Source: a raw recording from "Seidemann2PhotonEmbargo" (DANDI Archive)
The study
Two-photon imaging of primary visual cortex (V1) in an awake macaque during passive fixation, with flashing grating and Gabor target distractors. A short run of frames is triggered on each trial so that fluorescence can be compared with stimulus timing.

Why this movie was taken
It is one recording from that collection, not selected for its content, and may be uneventful. Subject: 11-year-old male rhesus macaque, left V1. One plane, 940 nm excitation, green emission, shown as a single grey fluorescence panel. The indicator, the pattern shown on each trial and the scale are not given; no structures are labelled. Trial 1 is imaged from 0.0 to 2.4 s, with the stimulus period from 0.3 to 1.7 s, when the trial ends with a late fixation break. The movie then cuts over 4.4 s without frames (after frame 71). Trial 2 is imaged from 6.8 to 7.5 s, fixation held, with the stimulus period from 7.1 s to past the clip's end. Times are inferred from an assumed 29.6 Hz. Frames are 5-frame running means within each trial, which blurs fast changes, with 1 px smoothing and fixed contrast (gamma 0.9). No motion or bleaching correction was applied here; orientation may be rotated or mirrored.

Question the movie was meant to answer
Does fluorescence in this V1 plane change in relation to the visual stimulus periods, and if so, where and when?

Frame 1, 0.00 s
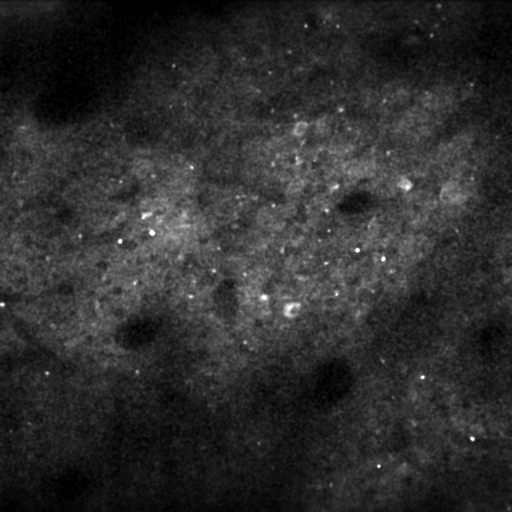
This is a patch of left V1 in an awake, fixating macaque, where excitatory and inhibitory neurons lie in a dense neuropil of dendrites, axons and glial processes, fed by blood vessels. In V1, a grating or Gabor falling in the cells' receptive fields drives thalamic and then recurrent cortical input, and neurons tuned to its orientation fire most. The green signal is probably a calcium indicator of the GCaMP type, though this is not stated; if so, spikes open voltage-gated calcium channels and the soma brightens within tens to hundreds of milliseconds, then dims more slowly as calcium is pumped out. The experiment asks whether that happens when the stimulus appears at 0.3 s.

The tissue is now in its pre-stimulus state, so this is the baseline. A few somata stand out as rings with dark centres, as expected for an indicator kept out of the nucleus, while most of the glow is diffuse neuropil. The dark ovals are probably vessels cut across, and the broad dim zones may lie under surface vessels or hold less indicator. The compact bright points could be boutons, dendrites in cross-section or lipofuscin, which is common in adult macaque cortex. Resting brightness alone cannot show which cells are firing.

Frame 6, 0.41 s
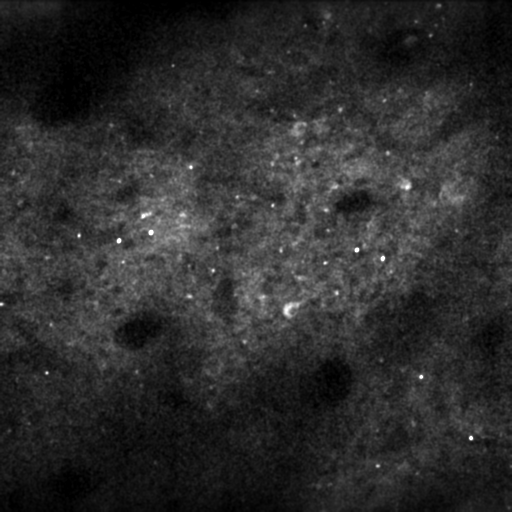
V1 is probably still in its pre-stimulus state. The labels run on past trial 1's stated end without a cut, so they must be stretched: with 29.6 frames per second this frame falls near 0.17 s of real time, and the 0.3 s stimulus onset falls near the 0.74 label. The neuropil dims by about 4% from the first frame instead of rising, so this is a drifting baseline and not yet a test of visual drive.

The clearest change is local: the compact bright body just above and beside the brightest soma fades steadily from the start and is faint now. Over the same period that soma looks less like a closed ring and more like a crescent, and several small points fade or sharpen. Calcium clearance after spontaneous activity could dim one bouton or dendrite this fast. A slight depth movement with pulse, breathing or posture could do the same and would also alter the soma's outline, although the soma's overall brightness hardly changes. Neither can be stimulus-driven, because the stimulus has not yet appeared.

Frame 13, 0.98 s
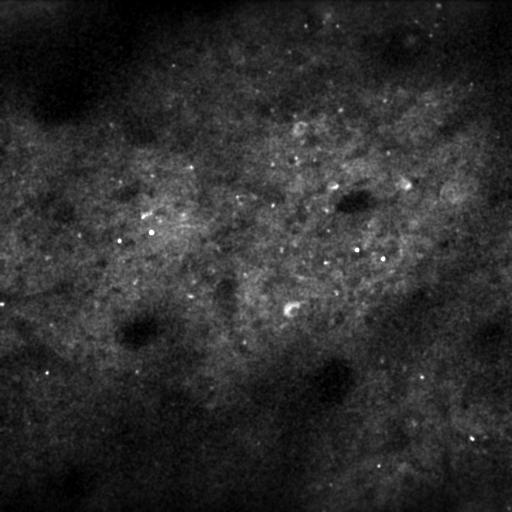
V1 is probably about 0.1 s past stimulus onset on the 29.6 frames-per-second clock, and its neuropil begins to brighten to the right of and below the central oval. The rise is only about 7% so far and starts around the 0.90 label. That delay suits visually driven spikes, which begin within tens of milliseconds in macaque V1, followed by the slower filling of a calcium indicator. The left-hand cluster stays nearly level, so this is a local change and not a brighter field.

One small body beside the central oval, probably part of a soma or a thick process, brightens earlier. It is faint at 0.41 s and already near its peak by the 0.66 label, about 0.27 s of real time, so it starts before the stimulus. Spontaneous activity or a small movement could explain it, but visual drive could not. Several compact points also fade, including some that may be lipofuscin, which does not report calcium. The brightest soma remains a crescent of nearly constant brightness.

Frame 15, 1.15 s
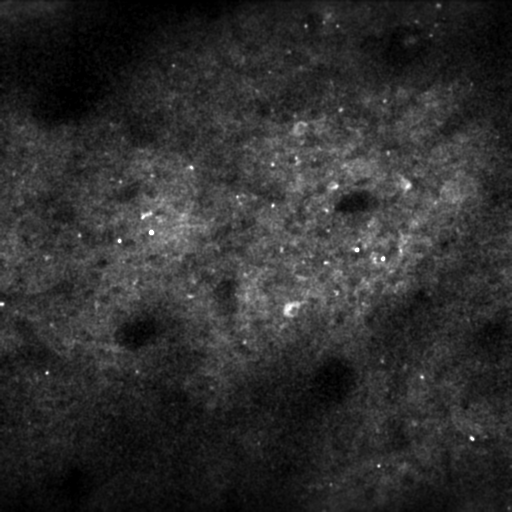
V1 neuropil to the right of and below the central oval is now brightening quickly, reaching about 16% above its pre-stimulus level roughly 0.17 s after onset on the 29.6 frames-per-second clock. Dendrites and axons in this part of the patch are probably taking up calcium as visually driven neurons fire; the left-hand cluster rises only slightly, so the response, if that is what it is, is regional.

Within that region a tiny body beside one of the two brightest compact points below the oval switches on: it is barely visible at 0.98 s, hints at 1.07 s and is distinct now, while the point next to it does not brighten. A dendrite or bouton filling with calcium could do this, and its timing matches the neuropil around it.

Movement in depth remains possible, because the large pale soma to the right of the oval loses its ring outline. However, compact points keep their positions, and the brightest soma keeps its level. The earlier body beside the oval remains bright, but its pre-stimulus start still separates it from this rise.

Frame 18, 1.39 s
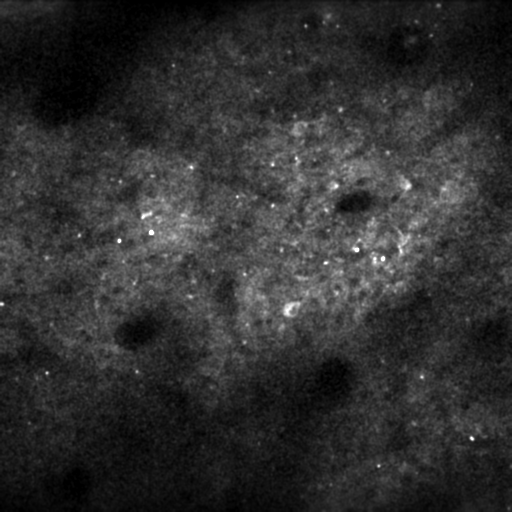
V1 is probably responding to the stimulus across the tissue to the right of and below the central oval: neuropil there is now about 30% above its pre-stimulus level, roughly 0.27 s after onset on the 29.6 frames-per-second clock. The left-hand cluster is up only about 4%, as expected if the active population occupies one part of the patch.

Near the paired compact points a thin forked process, probably a dendrite or a glial branch, nearly doubles in brightness and sharpens from 1.23 s, along with the tiny body next to one point. Small dark-centred outlines become clearer between that process and the brightest soma. They need not have moved into the plane: unlabelled somata and capillaries stand out when the neuropil around them fills with calcium. Nothing in this region has become appreciably darker, whereas a change of depth should remove some structures as it adds others.

The brightest soma looks more like a closed ring, so a slight movement may accompany the activity. The body beside the central oval stays bright overall but stands out less as its surroundings brighten.

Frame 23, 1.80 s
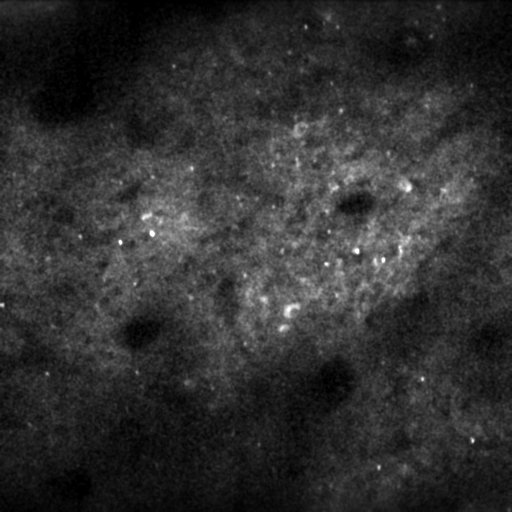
V1 neuropil to the right of and below the central oval reaches a plateau about a third above its pre-stimulus level, roughly 0.4 s after onset on the 29.6 frames-per-second clock. The stimulus is still on, so this is the peak of a probable visual response and not a post-stimulus state. The dim margin above the patch is also about 20% brighter, perhaps from active tissue out of focus, while the left-hand cluster is only slightly up.

A compact body just below the brightest soma appears for the first time, faint around 1.48 s, distinct by 1.64 s and roughly twice its earlier brightness now. It rises later than the forked process and the tiny body beside the compact point, as neighbouring processes might if their inputs arrive or accumulate at different rates. The separate body above the soma, which faded at the start, is also beginning to return.

Movement still complicates single structures: the soma again looks more open and the field starts to slide slightly. However, a slide does not by itself brighten one region's neuropil. Whether the rise is evoked or spontaneous cannot be settled without repeated trials.

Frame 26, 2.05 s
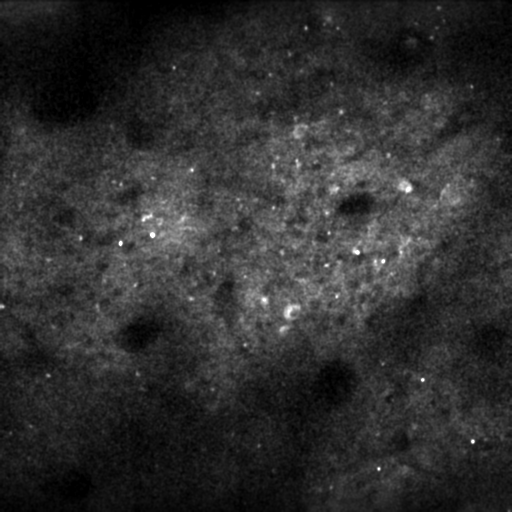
V1 neuropil to the right of and below the central oval begins to dim, falling from about 33% to about 27% above its pre-stimulus level while the stimulus period still has most of its course to run. Adaptation or a pause between flashes could end the driven activity; the flash timing is not given, so neither can be chosen. Calcium would then be pumped out faster than it enters.

The small structures in this region do not peak together. The body below the brightest soma dims a little and the forked process starts to fade from about 1.97 s, but the body above the soma is still brightening, and the bright cell to the right of the central oval has filled out. Different delays suit separate axons or dendrites better than a single shift of the plane would.

The tissue is nevertheless moving: points across the field slide together by slightly over one two-thousandth of the field per label step, a total still under half a percent of its width. Small dark patches emerge beside the oval and below it, perhaps unlabelled somata or capillaries, so a little depth change may accompany the slide.

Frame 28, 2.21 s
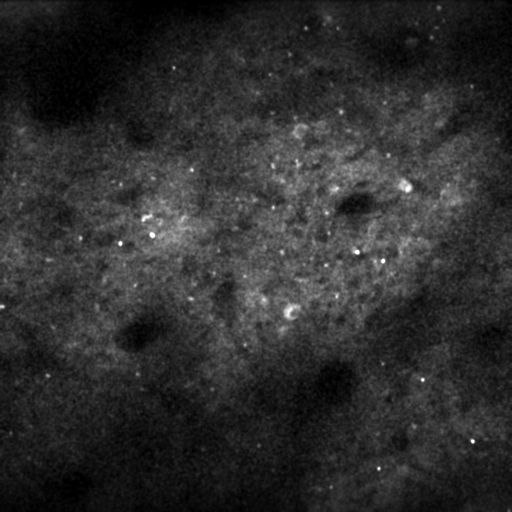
V1 neuropil in the brightened region is now falling quickly, to about 16% above its pre-stimulus level, roughly half its peak rise. Within it, the bodies above and below the brightest soma, the forked process and the tiny companion beside a compact point all dim as well. A shared loss of calcium after a burst of activity would do this, and the compact points among them stay bright, as expected of lipofuscin or other structures that do not follow the activity.

On the 29.6 frames-per-second clock this is about 0.9 s, with the stimulus period continuing until 1.7 s. The decline is therefore not an offset response: the driven neurons may have adapted, or one flash may have ended. Spontaneous activity that happened to rise near onset would also be free to fall now.

The brightest soma remains a thick crescent and the pale soma at the far right loses its outline, so small movements still affect cell shapes. The field has stopped sliding, however, and a region dimming by this much needs more than a slide.

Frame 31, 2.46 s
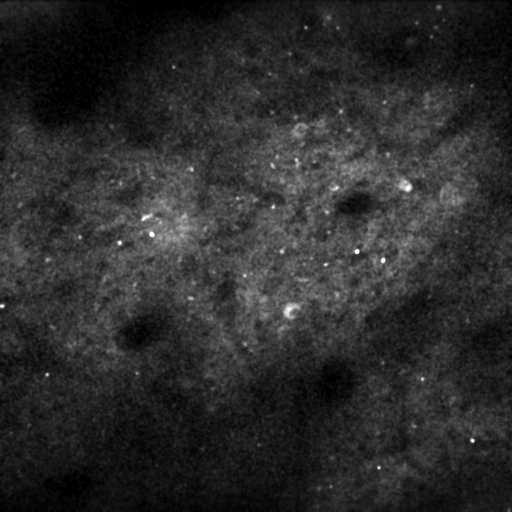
V1 neuropil to the right of and below the central oval has returned almost to its pre-stimulus level by about 1.0 s on the 29.6 frames-per-second clock. The whole rise and fall took about 0.6 s, and it ended while the stimulus period was still running. Calcium that clears within a few tenths of a second would fit a fast indicator and a brief burst of firing, after adaptation or between flashes.

The forked process, the tiny companion and the body above the brightest soma are faint again, so they followed the neuropil down. The bright cell right of the oval keeps part of its gain, which suits a different cell with a slower decline.

Small shape changes also continue as the field slides back. The pale soma at the far right regains a ring outline, the soma above the central oval shows a clearer dark centre, and to the left of the oval a dark elongated profile emerges, perhaps a capillary or an unlabelled soma. Such a profile probably reflects a slight depth change, but the compact points and main cell outlines show broadly the same plane as before the rise.

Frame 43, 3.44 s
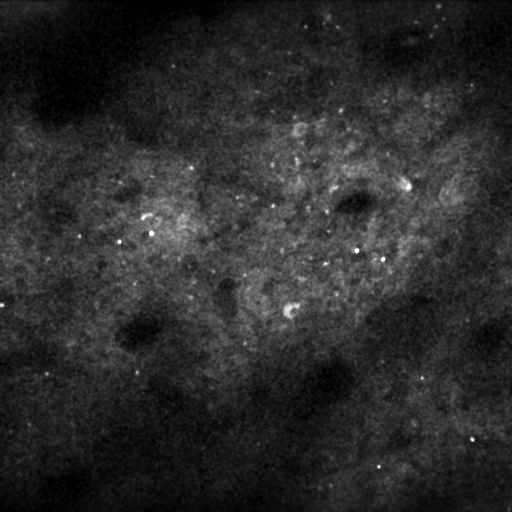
V1 spends most of this interval quiet, then begins a second rise. Neuropil to the right of and below the central oval stays within a few percent of its pre-stimulus level until about the 3.20 label, then lifts by about 7% by 3.44 s. On the 29.6 frames-per-second clock the new rise starts near 1.4 s, about 1.0 s after the first began, with the stimulus still on. A second flash could drive it, though the flash timing is unknown; a slow spontaneous fluctuation is the alternative.

During the quiet stretch a compact point left of the oval more than doubles around 2.79–2.95 s and has largely faded by 3.12 s, perhaps a brief calcium event in a bouton or dendrite, or a point crossing the plane. The body below the brightest soma stays only a trace, and the soma remains a crescent.

The lower-left margin has meanwhile dimmed steadily since the start, by about a fifth, unlike the region that rose and fell. A changing vessel shadow or a slight tilt of the tissue could cause this; it does not follow the stimulus.

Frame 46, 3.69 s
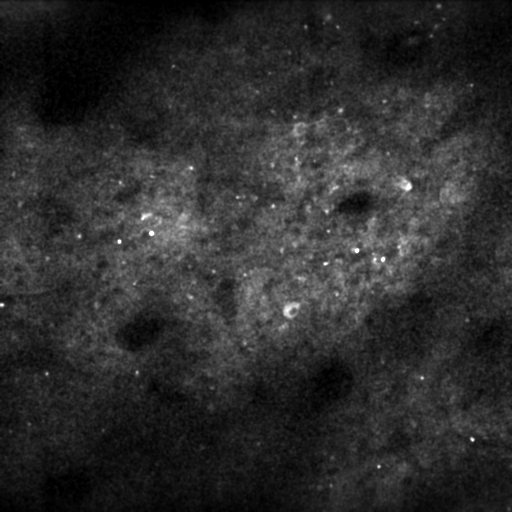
V1 neuropil to the right of and below the central oval is brightening a second time, now about 18% above its pre-stimulus level and still rising at about 1.5 s on the 29.6 frames-per-second clock. The left-hand cluster stays level, so largely the same part of the patch is active as before. The stimulus is still on, and a second flash or recurring cortical activity could drive it.

The same small structures come back with it: the companion of one compact point, the forked process beside the pair and, more faintly, the body below the brightest soma. They had brightened together near the 1.39–1.64 labels and faded with the neuropil. Return to one depth could restore such a set, but it would not also brighten the intervening neuropil by nearly a fifth while few places dim. Repeated activity in processes of the same local population is the simpler reading.

The brightest soma again looks more like a closed ring, so a small movement may recur with the activity. At the far left margin a thin curved fibre, probably an axon or dendrite, becomes visible.

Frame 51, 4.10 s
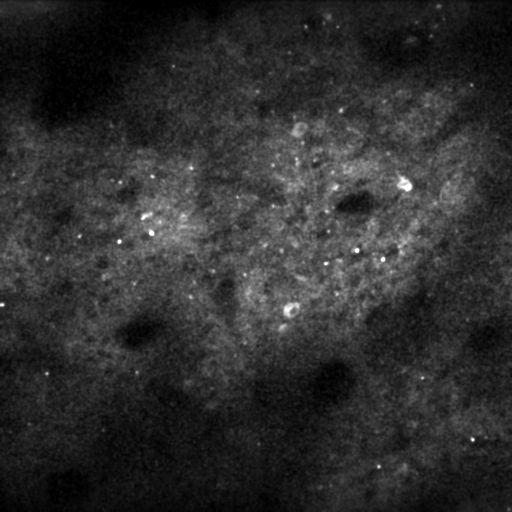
V1 neuropil reaches its second peak, about 20% above its pre-stimulus level to the right of and below the central oval, as the stimulus period ends near 1.7 s on the 29.6 frames-per-second clock. The peak is lower than the first, as adaptation would produce, but two rises cannot establish that.

Individual structures again follow different courses. The companion of the compact point below the oval fades after about 3.86 s while its partner holds steady, the body below the brightest soma brightens to its own second peak, and the cell to the right of the oval climbs to nearly one and a half times its early brightness and gains an irregular outline. That cell is a good candidate for a neuron taking up calcium, because it brightens during both rises and its neighbours do not dim.

Small dark gaps stand out beside the paired points and elsewhere in this region. Their floors have not darkened overall; the neuropil around them has brightened, so most are probably unlabelled somata or capillaries seen in stronger contrast. Calcium entry can therefore account for them without a new plane.

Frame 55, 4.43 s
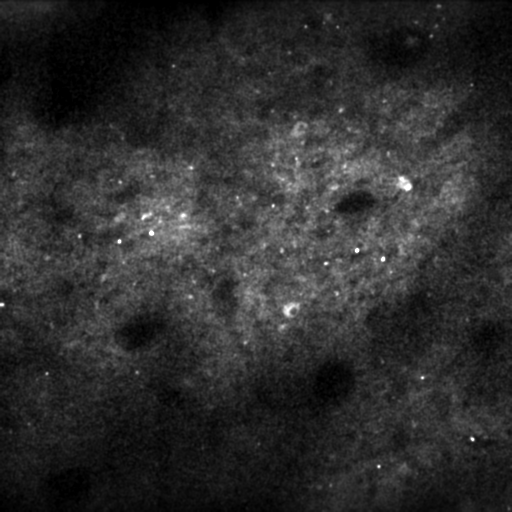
V1 neuropil to the right of and below the central oval starts to dim again, from about 20% to about 14% above its pre-stimulus level, just over 0.1 s after stimulus offset on the 29.6 frames-per-second clock. An evoked calcium signal should begin to clear about now, although the first rise also fell without an offset. The fixation break is placed at about the same time, but no sudden displacement accompanies it.

The forked process and the body below the brightest soma dim with the neuropil, while the bright cell to the right of the oval stays near its peak, as a soma with slower clearance might. In the left-hand cluster two different structures begin to brighten: a small body at its outer edge and a short horizontal process. Neither had taken part in the two earlier rises, so activity may be passing to another set of processes.

The soma above the oval thins to a partly open ring, the pale soma at the far right loses its outline, and a compact point left of the oval brightens. Slight movement probably contributes to these shape changes.

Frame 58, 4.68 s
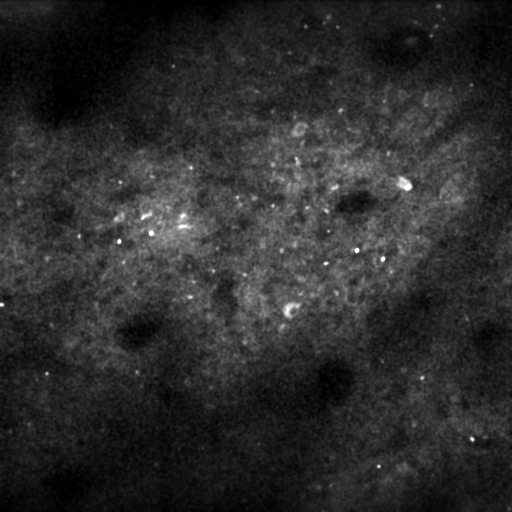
V1 neuropil to the right of and below the central oval continues to fall, reaching about 7% above its pre-stimulus level roughly 0.2 s after stimulus offset. Calcium is probably being cleared from the processes that filled during the second rise, as the forked process and the companion of the compact point are also faint again.

The left-hand cluster is doing the opposite. A short horizontal process, perhaps a piece of dendrite, brightens sharply to well above its earlier level, and the small body at the cluster's outer edge becomes distinct. Their two nearest compact points hold steady, and the neuropil between them is beginning to rise. Calcium entry after offset would fit an off-response, and activity linked to the eye movement that broke fixation would fit as well.

Some movement persists: the brightest soma opens from a ring into a crescent, the soma above the central oval forms a cleaner ring, and a compact point left of the oval fades after 4.51 s. These changes do not share the timing of the left-hand rise.

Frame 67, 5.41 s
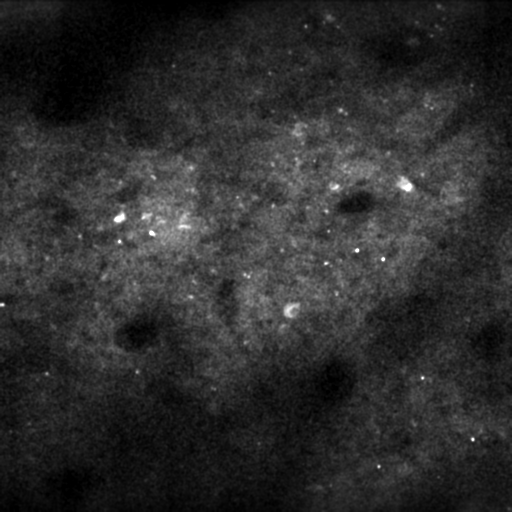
A small body at the outer edge of the left-hand cluster makes the strongest single-structure rise in this patch of V1, and calcium entry is now its likeliest cause. It climbs from a faint outline to nearly three times its earlier brightness by about 5.09–5.17 s and stays bright. A horizontal process nearby also peaks around 5.0–5.1 s, then begins to fade, and the surrounding neuropil rises by about 10%. The nearest compact points do not rise with them, and almost nothing in the cluster dims, unlike a change of plane. The rise began about 0.1 s after stimulus offset, so an off-response, or activity related to the fixation break, is possible; one trial cannot separate them.

Neuropil to the right of and below the central oval has meanwhile returned to within about 5% of its pre-stimulus level, so its second rise decayed over about 0.3 s after offset. The bright cell right of the oval stays high.

At 5.41 s several compact points look stretched and the soma above the oval loses its ring. The tissue is probably starting to jerk, with two positions blended by the frame averaging.

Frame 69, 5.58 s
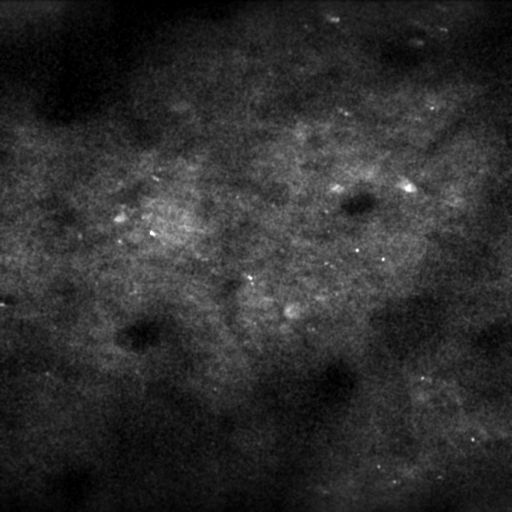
The cortex is probably making a fast, larger movement relative to the plane. Cells across the patch lose definition together: the brightest soma goes from a sharp crescent to a hazy disc, the horizontal process in the left-hand cluster fades until it is almost gone, and several compact points dim. Other points appear or strengthen beside the dark elongated profile and near the margins, some drawn out sideways, while the central dark oval shifts slightly. Frame averaging probably mixes old and new positions here, so the soma's dark nucleus has not necessarily filled with indicator.

The small body at the cluster's outer edge fades sharply with these neighbours. On the 29.6 frames-per-second clock this takes only about 0.07 s, too fast for ordinary calcium clearance, so the movement hides how its signal would have decayed. Neuropil to the right of the oval had already fallen back after stimulus offset and shows no further decline. Body movement after the fixation break is possible, but its cause is not visible.

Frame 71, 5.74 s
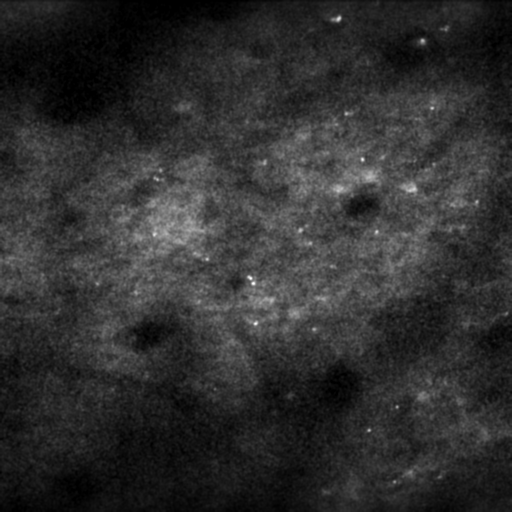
The cortex has probably moved farther than at any earlier point, both sideways and in depth, so the plane now cuts largely different cells and processes. The brightest soma shrinks from a hazy disc to a faint patch, which makes its blur at 5.58 s look more like a cell leaving the plane than two positions averaged together. The bright body at the edge of the left-hand cluster also fades into the neuropil, and the two compact points below the central oval vanish while new ones sharpen elsewhere.

Structures across the field slide the same way by about 1% of its width, somewhat more in some places than in others, and the dark elongated profile narrows to a small spot. Vessels running obliquely through the cortex would change in this way when cut at a new depth. This is what a real change of plane does to the patch: many places dim as others brighten, quite unlike the earlier one-sided neuropil rises.

The neuropil keeps its broad pattern about 0.65 s after offset, but its level can no longer be compared with the earlier plane. Trial 1 seems close to its end.

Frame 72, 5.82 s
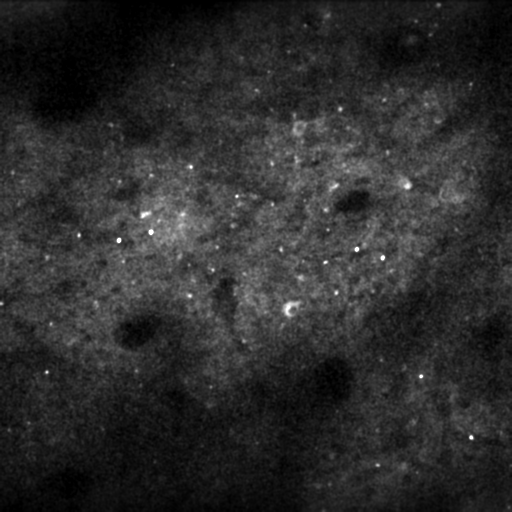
V1 has returned almost to its earlier depth, with the cells that had left view back together: the brightest soma is a sharp crescent around its dark nucleus, the soma above the central oval is again a small ring, the two compact points below that oval are bright, and the dark elongated profile has regained its length. The late trial 1 displacement was therefore reversible, as expected if living cortex shifted and then settled back.

This sudden restoration is the cut to trial 2, which falls after frame 71 and puts the real time near 6.8 s. The return itself happened unseen during the gap, so its speed is unknown.

The patch is at a new pre-stimulus baseline, about 0.3 s before the next onset. Neuropil to the right of the oval is back at its original level, and the lower-left margin has recovered its brightness. The body at the outer edge of the left-hand cluster and the bright cell right of the oval are both back near their early trial 1 levels although the plane matches well. Their trial 1 brightening was therefore transient, as activity would be.

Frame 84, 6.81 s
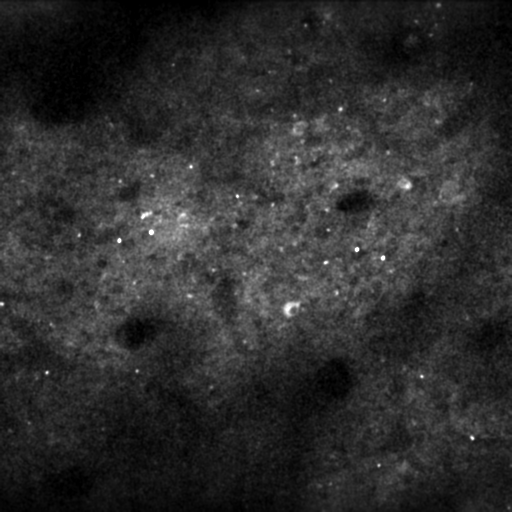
V1 has probably just received trial 2's stimulus: on the stretched-label clock onset falls near the 6.56 s label, leaving only about 0.1 s of real time since then. The neuropil shows no shared rise, but an indicator response would barely have begun, so this is not evidence that the patch is unresponsive.

The cells that do change mostly start before onset. In the left-hand cluster, the bright wedge resolves into a beaded bar by 6.32 s, perhaps a piece of dendrite, and a thin horizontal process beside it emerges at about the same time. By 6.48 s a dark gap opens to the right of the cluster, while the dark elongated profile gradually loses its lower edge. The cell right of the central oval fills out, and the pale soma at the far right becomes more disc-like.

Calcium entry would not open a gap, so slow depth drift probably continues even with fixation held. Its pre-onset start makes these changes poor evidence of visual drive.

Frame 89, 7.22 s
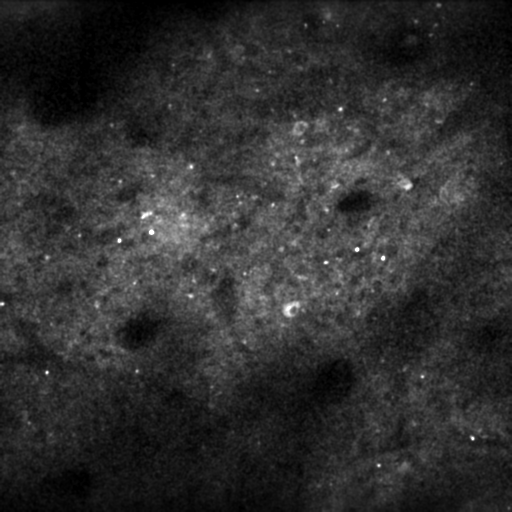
V1 shows a different and weaker pattern after trial 2's onset. On the 29.6 frames-per-second clock this interval runs from about 0.1 to 0.25 s after the stimulus appeared. In trial 1 the neuropil to the right of and below the central oval was by then about 30% brighter; now it has risen only about 3%. The left-hand cluster is likewise up by only a few percent, and its two brightest compact points hold steady.

The larger relative rise is in the dim margins above the patch and at its lower left, about 15–20% from 6.81 s. The upper margin also rose in trial 1, so active tissue out of focus may contribute, but the lower-left one did not. A different orientation or position of the stimulus could drive another set of cells; a change in scattered light or depth could also lift such dim areas.

Small shape changes continue: the brightest soma closes toward a ring, the soma above the oval gains a clearer dark centre, and the pale soma at the far right loses its disc-like outline. The forked process and the body at the cluster's edge do not brighten, so none of the trial 1 candidates repeats yet.

